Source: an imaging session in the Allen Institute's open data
# Four spots, one message: what a single visual cortex neuron hears

Four spots on the dendrites of one neuron in mouse primary visual cortex received nearly the same message for more than an hour. Three lay within 13 µm of each other on one branch. The fourth lay 55 to 66 µm away, on the other side of the cell body. They preferred the same gratings, watched the same patch of the screen, and received glutamate together even when the screen was blank. A spot lying between two of them took no part. The simplest explanation is that one presynaptic neuron contacts this cell four times.

That quartet is the exception. Most of the cell's other inputs were nearly independent of one another, and they disagreed about which stimulus matters. One fell almost silent whenever a grating appeared. A few became active when a grating failed to appear.

## The cell and the experiment

A cortical neuron collects thousands of excitatory synapses, each releasing glutamate with some probability when its axon fires. Here the neuron carried iGluSnFR4f, a fast fluorescent glutamate sensor of a family that can detect single vesicles in the living brain (Nature Methods, 2025, PMC12904790). Each flickering spot on a dendrite therefore reports what an axon delivers, before the receiving cell has weighted it. The spots are presumed synapses, though some may sense neighbouring terminals.

The mouse was a 17-week-old wild-type male, head-fixed on a running disc with no task. It ran for about 35% of the 73-minute session. Dendrites were imaged in two planes, which gave 112 release sites. Of these, 77 lay in the plane of the cell body, presumably on basal dendrites. The other 35 lay in a second plane, on branches that the experimenters assigned to the same neuron. The cell is probably pyramidal, but its layer is not documented. A calcium sensor in the cell body gave only a few clear transients, so the neuron's output is unknown.

Drifting gratings appeared for 0.37 s, once every 0.7 s. In a *mixed sequence*, 14 directions from 0° to 292.5° came in random order, along with stationary gratings and blanks. In a 27-minute *repetitive sequence*, one standard grating appeared 2,134 times. It was occasionally turned by 45° or 90°, held stationary or left out, 35 times each. The mixed sequence ran before and after it. Later came rapid gratings, then an *irregular sequence* of standards with unpredictable pauses. Replayed motion, films and small patches that mapped receptive fields ended the session.

Response sizes are changes in sensor brightness as a percentage of its baseline. Most are measured from the preceding grey, when release is still recovering from the last grating, so even a blank scores about 2%. All come from this one cell in one mouse.

## A few axons appear to make several contacts

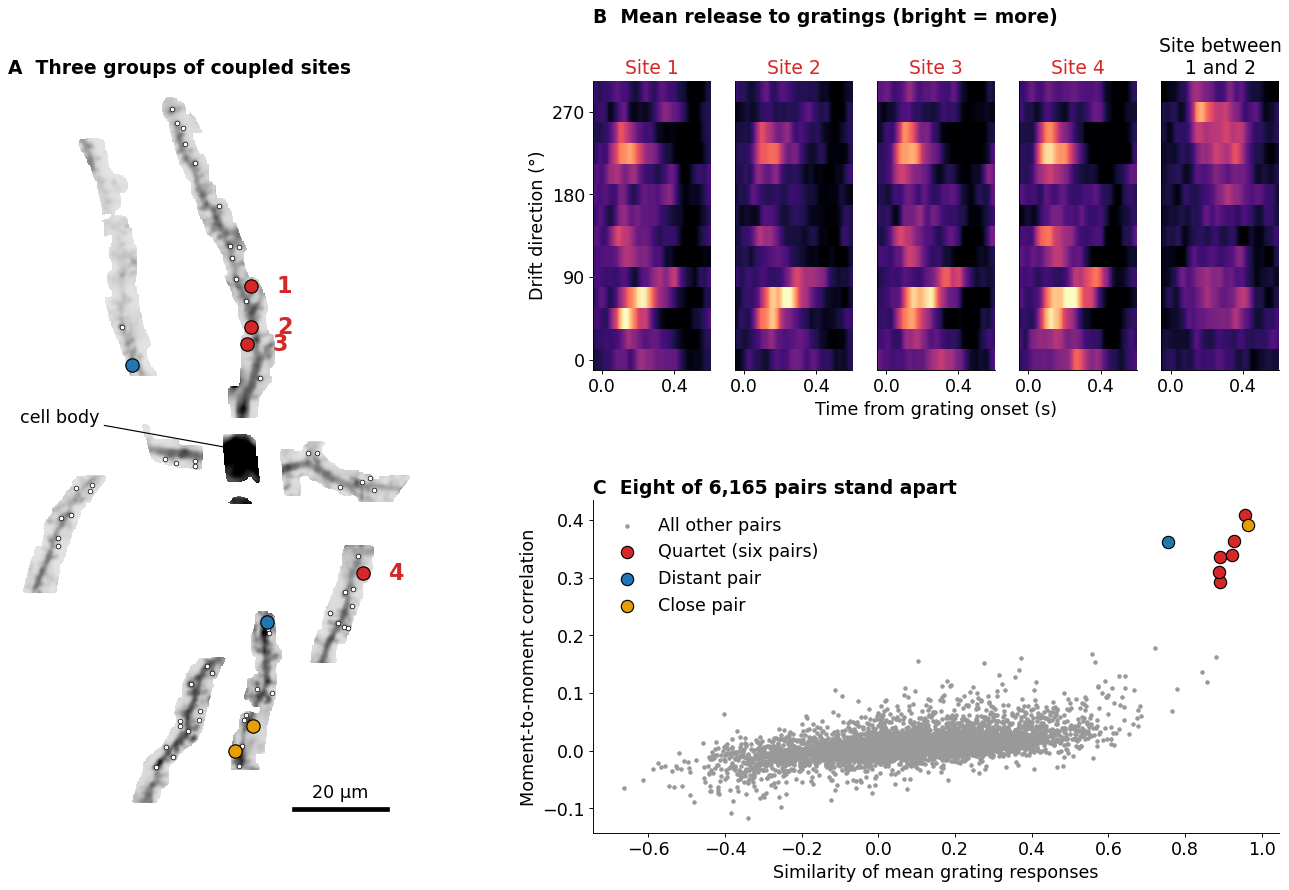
Among 6,165 pairs of well-separated sites, the typical moment-to-moment correlation was 0.006. Eight pairs stood apart, at 0.29 to 0.41, and no other pair exceeded 0.18 (panel C). The eight form three groups: the quartet and two isolated pairs (panel A, which shows the central branches).

The quartet's members shared a detailed fingerprint. Their response came progressively later as the drift direction turned from 45° to 90°, and they all had a second, early response near 225° (panel B). These patterns correlated at 0.89 to 0.96, and the four receptive field centres lay within about 2° of each other.

Similar taste does not explain the coupling. With the mouse still and the average response to the standard grating removed, the quartet's correlations remained 0.27 to 0.41. Thirty other pairs with similar grating responses had a median of 0.02 by that measure. The quartet also stayed coupled on a blank screen, at about 0.3, and in both halves of the session. Its fluctuations peaked together with no measurable lag, within a window about 90 ms wide. Tissue movement or spreading glutamate should have involved the site lying between two members, yet that site correlated with them at 0.04 or less.

The two pairs carried different messages. One, with its sites 62 µm apart on different branches, responded mainly when a grating vanished. It was coupled from trial to trial during the standards (0.48), but hardly at all in long blanks, and only weakly in the second half of the session, when one member's signal faded. The other, with its sites 7 µm apart, responded late to directions near 225°. Its trial-to-trial correlation during those gratings was 0.73, against 0.21 to 0.28 with a third site that had the same preference.

Shared axons are an inference, since tightly synchronised presynaptic cells could look similar. Anatomy makes the inference plausible. An electron-microscope map of mouse visual cortex found that 89% of 1,735 connections between layer 2/3 pyramidal cells used one synapse and 9% used two. Only five used four or more, although the small block of tissue must have missed contacts. Twin synapses lay a median of 46.5 µm apart (Dorkenwald et al., 2022, eLife). The spacing seen here fits, though the source of this axon is unknown.

The copies were imperfect. When three members of the quartet showed a large event beyond their usual response to the standard, the fourth joined in 45 to 61% of cases, against 4 to 5% by chance. Imaging noise causes some of those misses, and independent release failures probably cause others. Several contacts would let one presynaptic cell be heard reliably through unreliable synapses.

## The inputs agree on where to look but not on direction

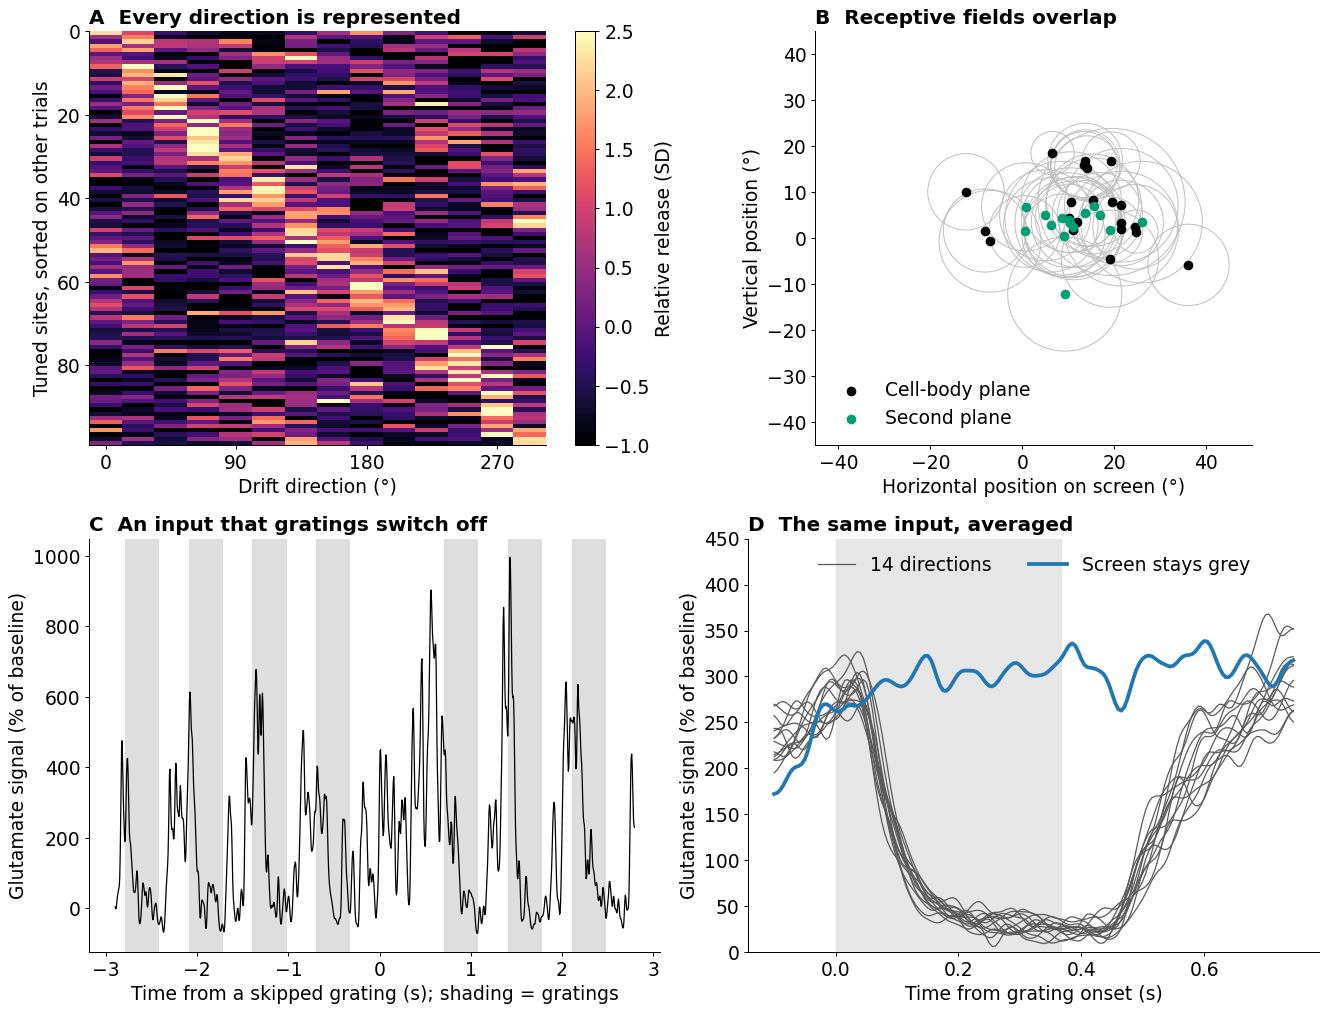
Nearly every site was visual, and 99 of the 112 distinguished between grating directions. Each of the 14 tested directions was the favourite of between 5 and 12 sites, no different from an even spread (panel A). A site's favourite raised its signal by 27% on average, measured on trials not used to choose it. The average over all sites rose by only 5 to 9%, whichever direction was shown. Around the cell body, the pooled response peaked at 11% for 225°, but that peak came from just three strong sites: the close pair and the third site sharing its preference. Without them, 225° evoked an ordinary 6%.

Individual preferences lasted. Tuning curves in the cell-body plane, measured before and after the repetitive sequence, had a median correlation of 0.62, against about zero between different sites. Because the gratings were brief, a preference may partly reflect where the stripes fell as well as how they moved.

There was much more agreement about position. Seventy-five sites had a detectable receptive field. The 37 with a clean, single excitatory field had a median width of 19°, about the size of the mapping patch, so the true fields may be smaller. Of their centres, 84% lay within 15° of a common point (panel B). Both planes looked at about the same place.

Neighbours on a dendrite were only slightly alike. Leaving aside the coupled groups, sites 2 to 10 µm apart had a tuning correlation of 0.09, against zero for more distant sites (p = 0.003). Earlier work found little clustering by orientation on mouse dendrites (discussed by Kirchner and Gjorgjieva, 2021, Nature Communications). Stray light between neighbours could contribute to an effect this small.

The likely cause of this arrangement is the cortical map itself. In the mouse, nearby neurons share a region of visual space but have intermingled orientation preferences, so a dendrite that samples local axons inherits both properties. If this cell's output is sharply tuned, the sharpness probably depends on synaptic strength, inhibition and spike threshold, none of which the sensor sees.

## One input signals the absence of pattern

Averaged over directions, gratings raised release at 59 sites and lowered it at five, compared with a blank screen. One of the five behaved almost like a switch (panels C and D above). On a grey screen it received a continuous barrage of glutamate that held its signal about 300% above baseline. A grating cut that by 87%.

All 14 directions worked, and so did a stationary grating. The fall was half complete 90 ms after the grating appeared, and was visible on 93% of 887 single presentations. Release recovered halfway about 180 ms after the grating ended. Its level between gratings was about the same whether the mouse ran or stood. Small patches suppressed it within a region about 30° wide, so it reports the local absence of contrast. Its grey-screen signal later fell by more than half, which could reflect adaptation, bleaching or a shift of focus.

Such "suppressed-by-contrast" neurons have long been reported as 1 to 5% of cells in the visual system. In mouse visual cortex, many are inhibitory VIP interneurons (Millman et al., 2020, eLife). This session shows the same kind of signal arriving as glutamate, and so presumably from an excitatory cell. That cell could be thalamic, or a cortical neuron under strong, untuned inhibition. Either way, a grating removes some excitation from this neuron while adding other excitation.

## On a blank screen, the inputs mostly go their own way

The longer grey pauses supplied about three minutes without a stimulus. The inputs did not rise and fall as a body. The median correlation between sites was 0.004, and the strongest shared pattern accounted for only 2% of the variance. Imaging noise lowers both figures, but the quartet shows that strong coupling was detectable in the same pauses.

A faint trace of visual organisation remained. Pairs with similar grating responses, in timing as well as direction, correlated at 0.025 on the blank screen, against 0.002 for dissimilar pairs. Across all pairs this relation was weak (r = 0.14) but exceeded shuffled comparisons. Similarity of direction tuning alone predicted nothing detectable.

Presynaptic cells that respond at the same moment probably share some of their own inputs, which would keep them loosely linked between stimuli. Most pauses lasted 1.5 s or less, however, so lingering effects of the last grating may contribute.

## Running strengthens the early part of the visual response

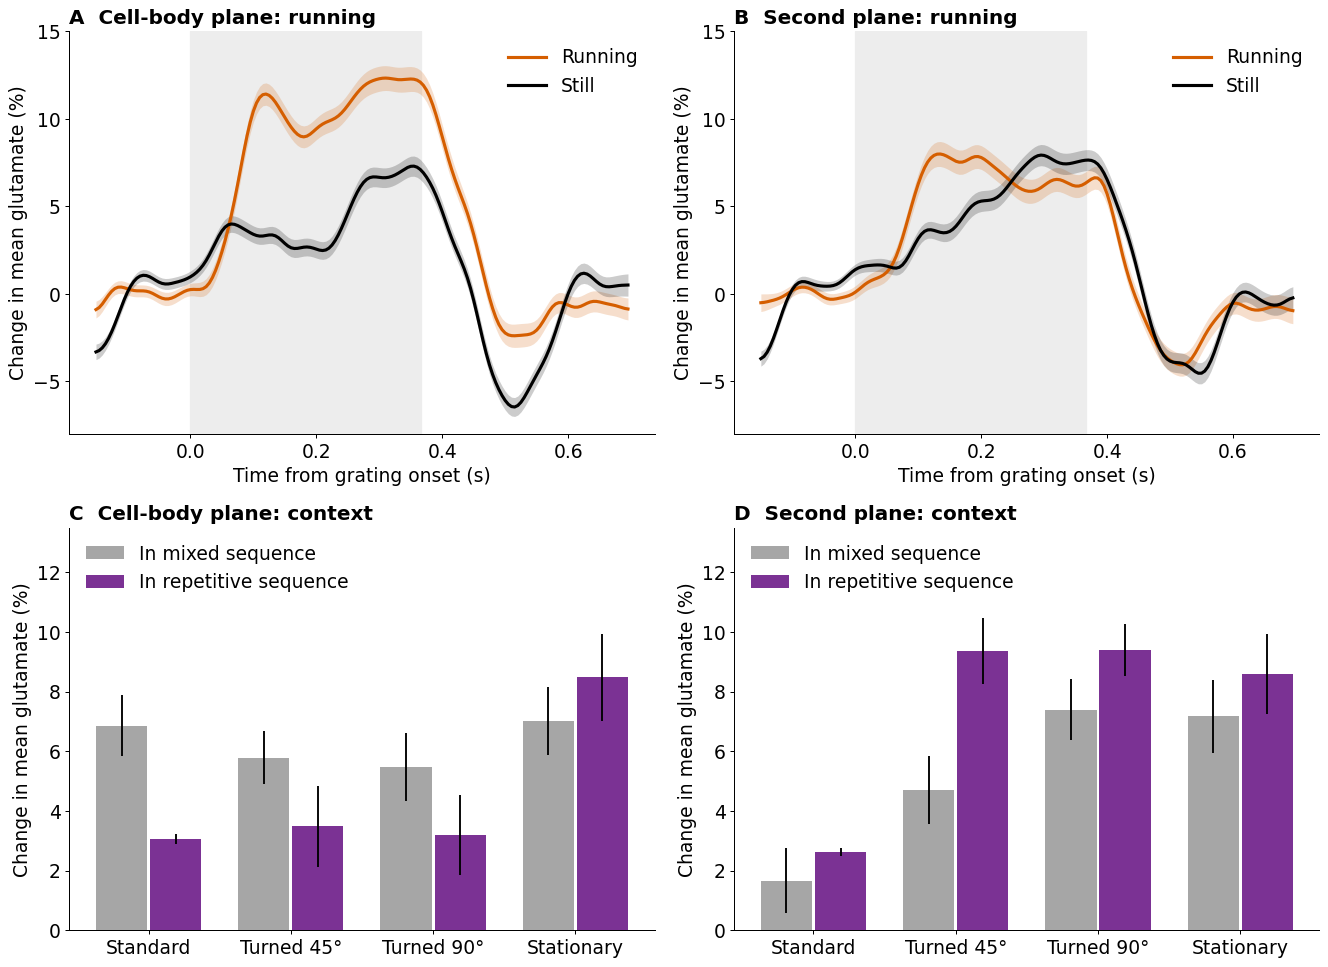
Around the cell body, the average response to mixed gratings was 9.7% during running and 4.5% at rest (panel A; bands and error bars show standard errors). The gain was unevenly shared. About a third of the 77 sites were significantly enhanced, and about a tenth were reduced.

The largest change came early. From 80 to 200 ms after a grating appeared, running tripled the response in the cell-body plane, from 3.1% to 10.1%. It doubled the early response in the second plane, from 3.7% to 7.3%. Input did not begin detectably sooner: the typical site's timing shifted by 5 ms or less. At rest the second plane caught up later in the stimulus, so its overall response barely differed between states: 6.0% running and 5.3% still (panel B). With so few sites, that contrast between planes is tentative.

Running did not simply brighten the dendrites. During long grey pauses it changed the signal by only about two percentage points, downward in one plane and upward in the other. The gain was locked to the stimulus, which argues against a movement artefact.

Excitatory neurons in this area are known to respond more to visual stimuli during locomotion, while being largely unaffected by it in darkness (Pakan et al., 2016, eLife). Here the gain is already present in the arriving glutamate, so this cell could inherit it from other neurons. Arousal or a change in eye position could contribute, as neither pupil nor gaze was available.

## Repetition weakens input near the cell body, and surprise adds little overall

In the cell-body plane, the standard grating evoked 6.9% when it was one stimulus among many and 3.1% when it was repeated (panel C above). The loss was clear at rest (4.9% to 1.4%) and uncertain during running (9.9% to 6.5%, p = 0.06). A much-repeated grating seen while running delivered at least as much input as an infrequent one seen at rest. The second plane showed no such loss.

Fading of the recording does not explain the loss. The same grating evoked 8.1% in the mixed sequence beforehand and recovered to 5.6% afterwards. The response to all directions also fell, from 7.8% to 5.6% over that half hour, partly because the mouse ran less. In the irregular sequence, lengthening the pause from 0.13 to 1.5 s raised the signal during the next grating by about two points around the cell body and four in the second plane. Repetition had cost about three points by that measure, so recovery may begin within seconds. Reduced presynaptic firing and depleted vesicles could both cause the loss, and the sensor cannot tell them apart.

Rare gratings offered little evidence of a general surprise signal. Around the cell body, turned gratings evoked only 3 to 4% as oddballs, against 5 to 6% in the mixed sequence, a difference within the noise. The stationary oddball evoked 8.5% against 7.0%. Its excess became significant, at about four points, only if the preceding grey level was ignored.

In the second plane, oddballs evoked more than three times the response to the standard (panel D). Much of that was ordinary tuning, because those inputs responded poorly to the standard in either context. Only the 45° oddball clearly beat its own control, recorded mostly afterwards, at 9.4% against 4.7% (p = 0.004, one of six such comparisons).

Population recordings place adaptation early, in layer 4, and extra responses to oddballs later, in layer 2/3 (Gallimore et al., 2023, bioRxiv). This neuron seems to receive adapted input around its cell body and some oddball enhancement on other branches. It is tempting to read those branches as apical dendrites receiving feedback, but that is a guess.

## A few inputs respond to a missing grating

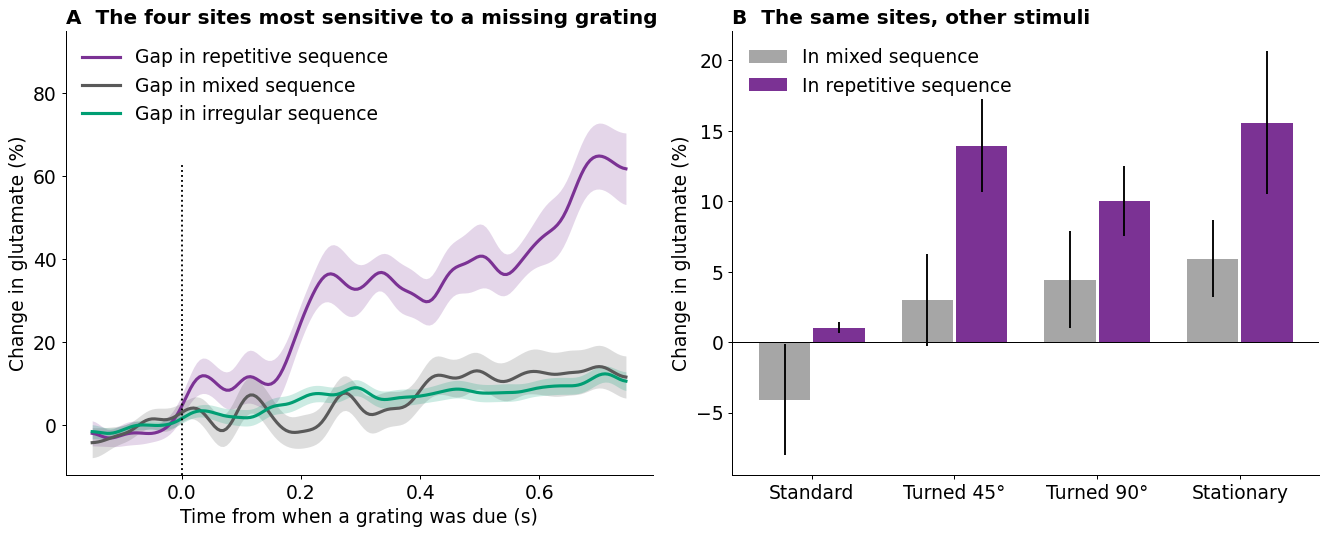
A skipped grating leaves about a second of grey screen, and some inputs simply like grey. The suppressed input described above, for example, carried on releasing through the gap whether or not the sequence was repetitive. A response to a broken pattern should be larger in the repetitive sequence than in equally long gaps elsewhere.

A handful of sites behaved that way. Averaged over the four strongest, whose timing differed, release rose about 200 ms after the grating was due and stayed high until the next one arrived (panel A). Picking the best sites flatters them. When they were picked on half the trials and measured on the rest, the response was 30% in the repetitive sequence, against 10% in the mixed sequence and 6.5% in the irregular one. The four responded about equally during running and rest.

The evidence is limited by having only about 30 usable omissions. Just one site passed a strict individual test against both kinds of control gap. Three of the four lay in the second plane, where the pooled response was also larger than in either control (9.8% against about 5.5%, p ≈ 0.02). Around the cell body, the pooled response exceeded that to irregular gaps, but beat mixed-sequence gaps only if the preceding grey level was ignored.

These were not dedicated error detectors. All four were ordinary tuned inputs that preferred directions far from the standard and barely responded to it. They also tended to respond more to the other oddballs than to the matching controls, though only the 45° turn reached significance (panel B).

One possible mechanism needs no explicit prediction. Each standard may inhibit cells tuned to other directions, while long disuse leaves those cells more excitable. When the standard is missing, they escape. The irregular sequence used the same grating and produced little of this response, hinting that a steady rhythm or long exposure is required. But it began 11 minutes after the repetitive sequence ended, so slow change in the inputs remains possible too.

